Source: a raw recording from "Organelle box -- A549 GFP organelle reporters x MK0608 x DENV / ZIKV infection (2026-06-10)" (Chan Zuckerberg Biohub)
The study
Live A549 human lung adenocarcinoma cells carry one GFP organelle marker and one mCherry virus reporter per well, and are filmed with or without virus, and with the antiviral MK-0608 (an inhibitor of viral genome replication) or its solvent DMSO. The collection allows these arms to be compared; nobody chose this field for what it shows, and it may be uneventful.

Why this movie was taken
It is one field of the dengue virus plus 30 uM MK-0608 arm. Top left: GFP-TOMM20 (mitochondrial outer membrane), a maximum projection that may not span the whole cell depth. Top right: label-free phase, one plane. Bottom left: mCherry pAL40, a dengue infection sensor; from general knowledge, not the record, such sensors are anchored in the endoplasmic reticulum and enter the nucleus once the viral protease cuts them. Bottom right: merge, GFP green, mCherry magenta. Spinning-disk confocal, 0.352 µm per pixel, gamma 0.7, fixed contrast; bright parts can saturate. Only 4 frames, at 0, 6, 12 and 18 h; filming began a few hours after virus was added, dose not given. Cells can move, divide or detach unseen between frames. No bleaching, drift or focus correction.

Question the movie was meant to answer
In dengue-exposed cells given MK-0608, do the sensor's distribution, the mitochondria or the cells change over 18 h, and if so, in which cells and when?

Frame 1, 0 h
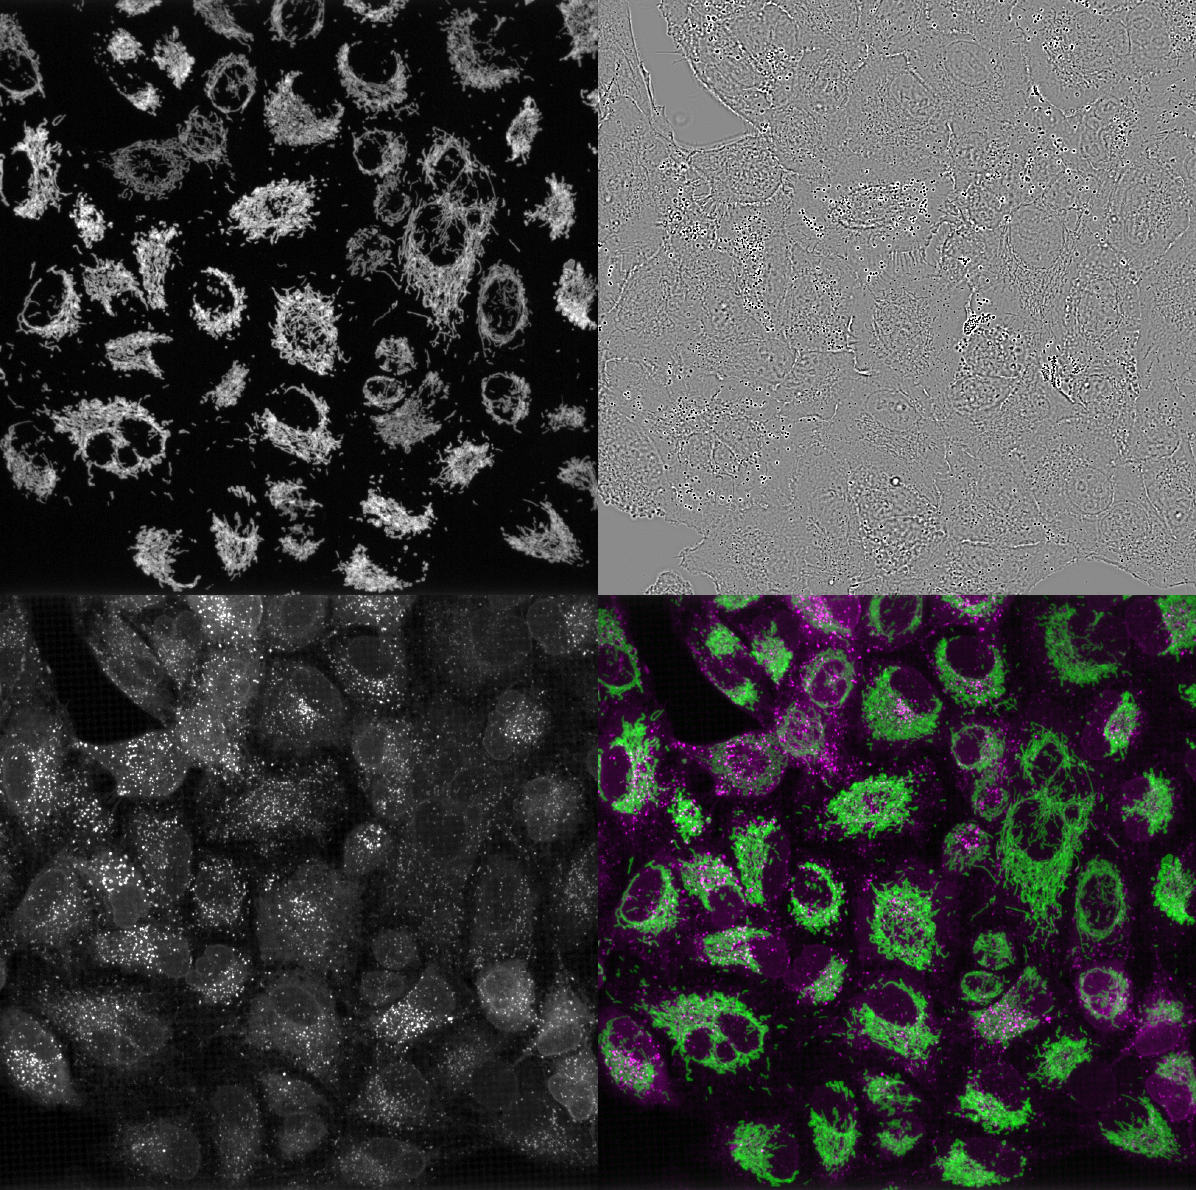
These A549 cells form a nearly closed epithelial sheet, exposed to dengue a few hours earlier. Dengue translates its incoming RNA at the ER, where its protease cuts the polyprotein, and then copies the genome on remodelled ER membranes. MK-0608, a nucleoside analogue, inhibits the viral polymerase (shown for the related Zika virus, PMC4862633). It does not directly block translation of incoming genomes, so sensor cleavage should come later or stay weaker than without drug, rather than be impossible. In other work, the dengue protease cuts mitofusins and impairs mitochondrial fusion (PMC4696832), so TOMM20 offers a second readout.

At this starting point the mitochondria look healthy: most cells hold tubular networks packed around or to one side of the nucleus, with a few short fragments at the periphery. Cells differ, though. One very large cell has long, sparse filaments, and another wraps its network around several rounded spaces, probably multiple nuclei or nuclear lobes.

The sensor varies in level between cells and sits in bright cytoplasmic puncta, probably mCherry accumulating in lysosomes, over a diffuse haze. In many cells a thin rim outlines the nucleus, as expected of an uncut reporter in ER continuous with the nuclear envelope. The faint, even signal over several nuclei also occurs in uninfected wells, so it is baseline, not infection. Phase shows spread, attached cells, some full of granules, around small cell-free gaps, without widespread rounding.

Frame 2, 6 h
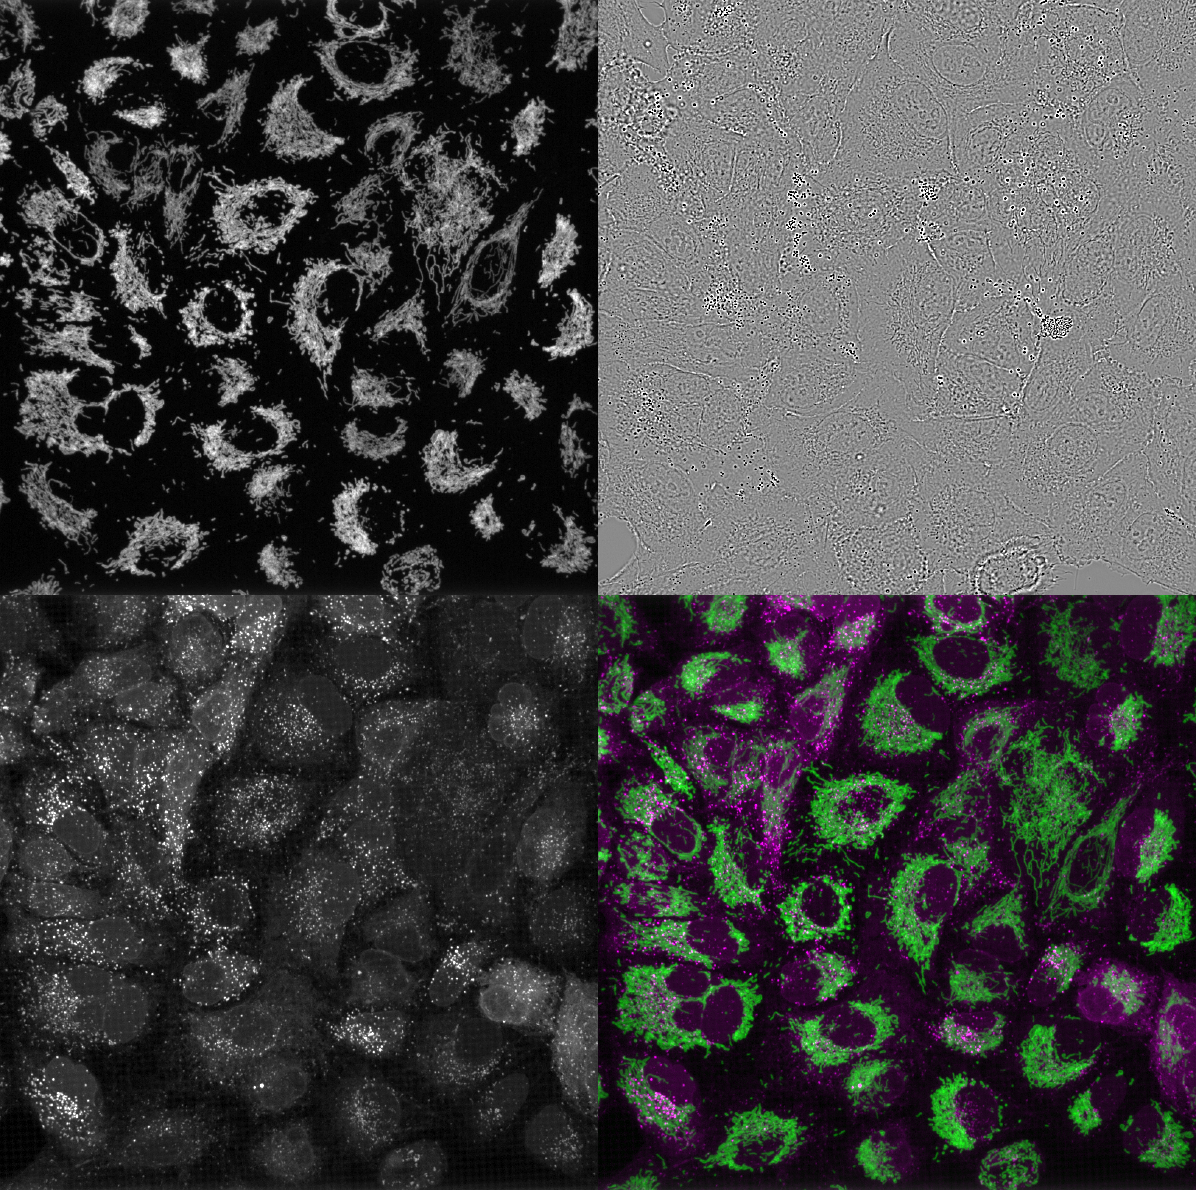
The sheet keeps remodelling, and its cells show no clear shift toward infection. Over these 6 h, cells have spread or migrated into the large upper-left gap until only a sliver remains, and the lower-left gap has shrunk, so the cells remain motile and adherent.

Mitochondria have moved with cell shape. In the very large cell, the network now lies across the middle, with long filaments trailing from it, while a neighbour that probably was an oval cell at 0 h has drawn out into a spindle with tubules aligned along its axis. Most networks are still tubular, arguing against widespread fragmentation. One cell at the bottom edge has rounded up, its mitochondria spread through a compact disc; it is probably entering mitosis, though detachment is possible.

The sensor remains mostly puncta over haze, with rims around nuclei. A bright cell near the right edge has diffuse signal over its nucleus, but it was already bright at 0 h, so this need not mean cleavage. The virus itself is not simply at too early a stage: in two dengue fields given only the solvent, many nuclei have already filled with sensor by this time. The quiet here therefore fits MK-0608 holding back protease build-up, although one well per arm leaves a difference in virus dose possible.

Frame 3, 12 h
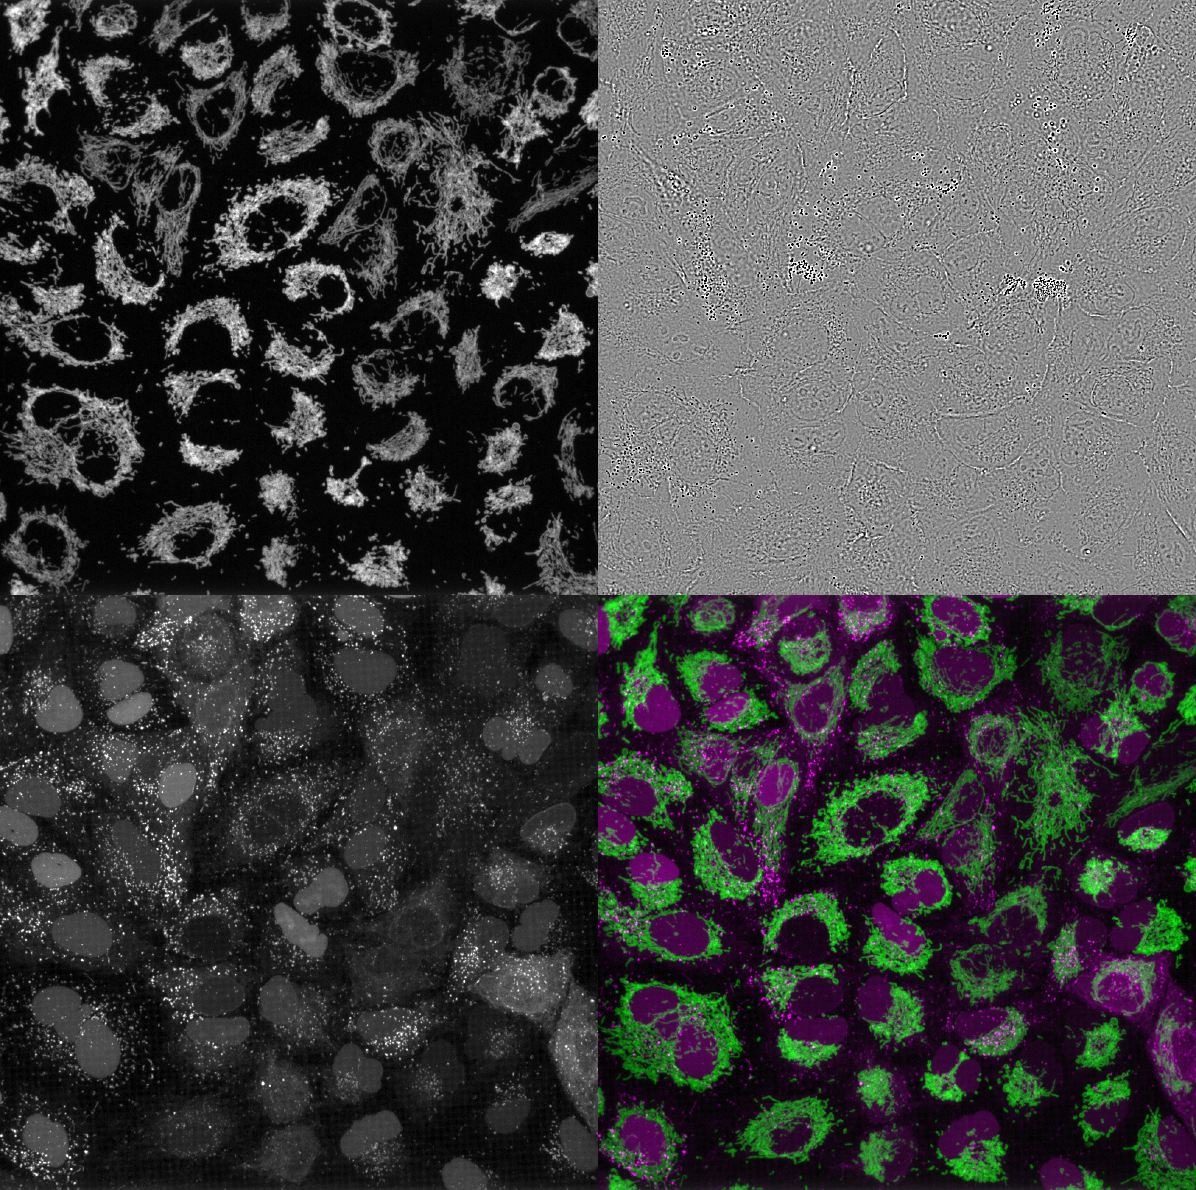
The sensor has now moved into the nuclei of many cells, the first strong sign that dengue protease is active here. Between 6 and 12 h, smooth mCherry filled nuclei across the sheet while the surrounding haze dimmed, so reporter was redistributed rather than simply made in larger amounts. Uninfected wells, with or without MK-0608, show no such filling, so it depends on the virus; neither the drug nor routine host proteolysis releases the sensor alone. Incoming genomes may yield enough protease, or the drug may block replication incompletely. Solvent-treated dengue fields reached a similar state by 6 h, so entry here comes roughly one frame interval later.

The response is uneven. The large oval cell near the centre still has a dark nucleus, and the bright cells at the right edge keep mostly cytoplasmic signal. Two dim neighbours of the bright cells also retain haze, one with a clear nuclear rim, so uncut sensor is not confined to cells with a high reporter load. Puncta persist, as expected if they are a separate, probably lysosomal, pool.

Sensor fills two nuclei or lobes in the multilobed cell, supporting that earlier reading. Mitochondria do not shift with the sensor: short pieces and small rings occur in some cells, including the oval one, but the sheet's networks are no shorter on average than at 6 h, and the very large cell stays filamentous. The cells stay attached, and the remaining gaps have closed.

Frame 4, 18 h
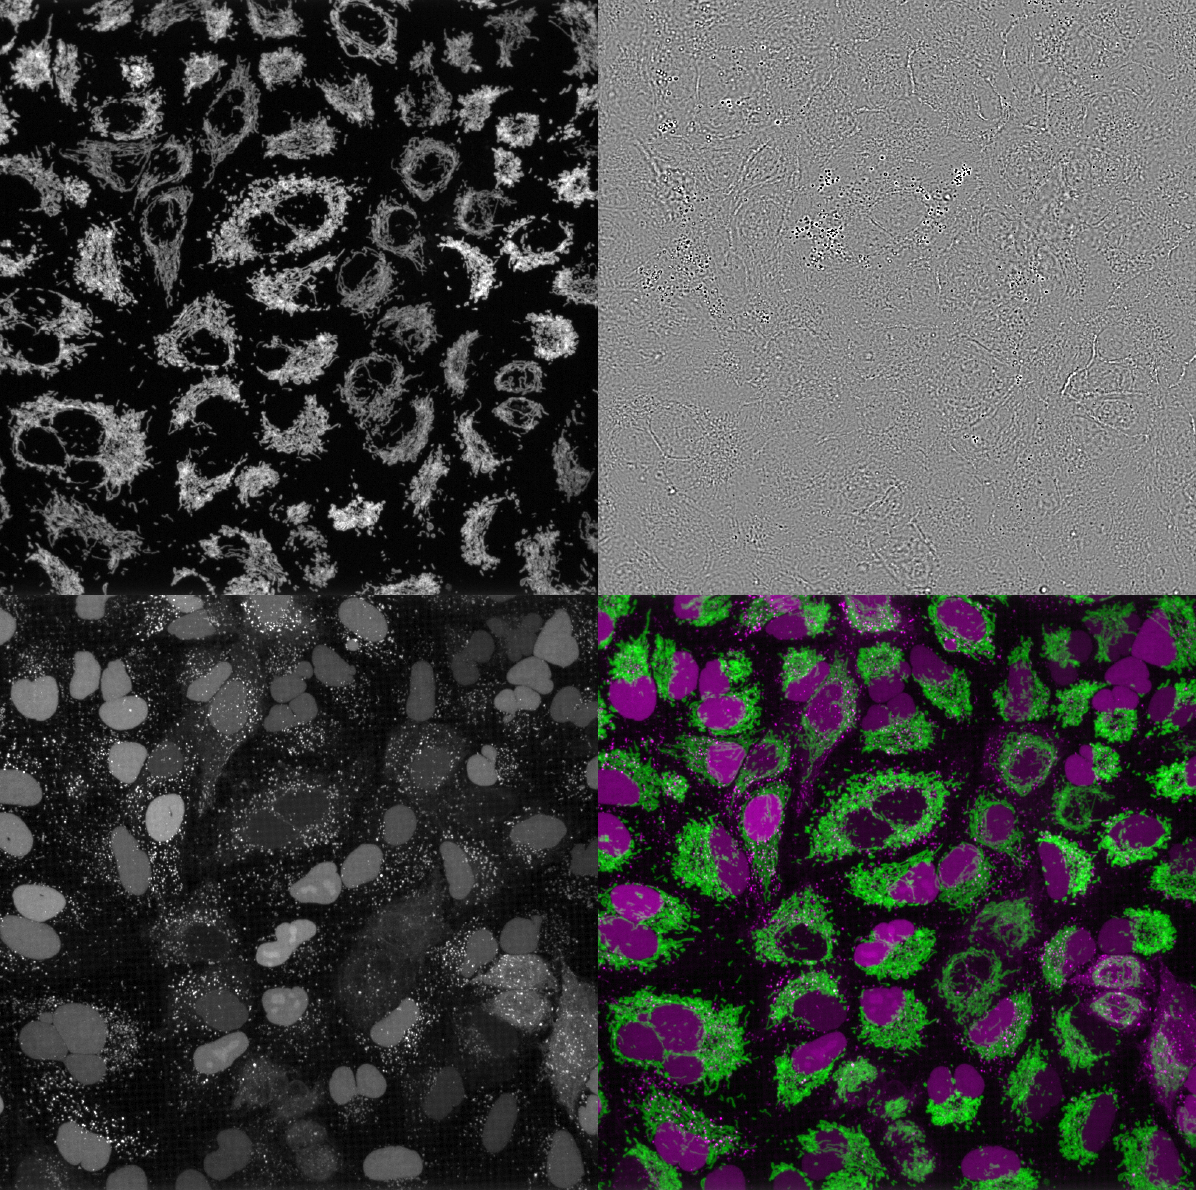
Sensor cleavage has continued: released mCherry now fills most nuclei, the brightly filled ones have risen from about 10 to about 25, and haze stays low around them. Even the large oval holdout shows faint signal, about half again above 12 h, in what now look like two nuclei, and the multilobed cell shows three filled nuclei or lobes. Because cleaved reporter can accumulate, this need not mean that genome replication is rising. Solvent-treated dengue fields hold about 34 or 35 such bright nuclei now, and filled nuclei there are typically brighter, so the treated cells are still behind.

One bright right-edge cell has apparently divided, leaving two small adjoining cells with matching mitochondrial rings. Both keep mainly cytoplasmic sensor, as does their bright neighbour, so division alone does not explain nuclear entry. Two dim cells beside them still keep haze and largely unfilled nuclei, as does a cluster of about four small cells near the bottom edge, probably daughters of a pair present since 0 h. A high reporter load outrunning the protease could explain the bright cells but not the dim ones. Many holdouts may be uninfected or carry little protease.

Short mitochondrial pieces and rings persist, especially in the oval cell, but neighbours remain filamentous. The very large filamentous cell is no longer recognisable, its fate unseen. The sheet stays attached, without widespread death.

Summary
Dengue genomes entering these A549 cells are translated at the ER, producing a protease that cuts the anchored sensor and releases mCherry into the nucleus. MK-0608 should stop the polymerase copying the genome, but does not directly block that first translation. At 0 and 6 h, sensor lay in puncta, haze and nuclear rims, as in uninfected wells, while cells moved into gaps in the sheet. Between 6 and 12 h, many nuclei filled as haze fell, and by 18 h most were filled: bright nucleus-sized areas numbered 2, 2, 10 and 25 over the four frames. Entry within one interval across separate cells fits exposure at about the same time better than slow spread from a few cells. A minority, both bright and dim in sensor, lagged or kept it in the cytoplasm, and some apparently divided. Mitochondria moved with cell shape without a sheet-wide change in length, and the sheet remained attached without widespread death.

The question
Sensor distribution clearly changes: the 6 and 12 h frames bracket nuclear entry, and 18 h shows it in most cells. Exceptions are the bright right-edge cells, a dim pair beside them, a small cluster near the bottom, and the oval cell, which becomes only faintly positive. Uninfected fields with MK-0608 or solvent show no nuclear filling through 18 h, so entry depends on the virus. Solvent-treated dengue fields filled earlier: 3, 12, 31 and 35 bright areas in one, 0, 11, 29 and 34 in another. A second field of the treated well gave 1, 2, 2 and 19. MK-0608 therefore probably delays sensor cleavage by about one frame interval and weakens it without preventing it, although one well per arm cannot exclude a difference in dose. Mitochondria show no change that tracks infection: short pieces and rings also occur in uninfected wells, and the oval cell's network was already short at 6 h. Cells close gaps and stay attached. Whether the remaining protease comes from incoming genomes or residual replication needs viral RNA measurements.

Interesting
First, the drug seems to postpone the signal more than abolish it. In other work without drug, a similar sensor entered nuclei from about 8 h after dengue infection and reached half its maximum near 14 h (PMC9640912). Slow translation of uncopied genomes could give a late, weak signal; leaky replication would give a delayed but steepening one. Confidence in a delay is moderate, in its cause low. Frequent imaging over a range of MK-0608 doses, with NS3 and viral RNA measured, would separate them.

Second, several cells hold paired, lobed or indented nuclei at 18 h. Such nuclei are at least as conspicuous in solvent-treated dengue fields, so the drug is not required; failed cytokinesis or ER remodelling pressing on nuclei could explain them. Confidence that such shapes exist is high, but that infection increases them is low: the multilobed cell predates filming, and nuclear mCherry makes shapes easier to see. DNA and lamin labels, with uninfected wells, would tell.

Third, several cells retaining cytoplasmic sensor have dim, filamentous TOMM20 networks, and sensor-retaining clusters in a second treated field include similar cells. This may mark a less permissive state or simply different reporter expression. Confidence is low to moderate: the oval holdout has bright, short mitochondria, and one dim filamentous cell has a very bright nucleus. Single-cell tracking followed by staining for NS3 and viral RNA would test it.

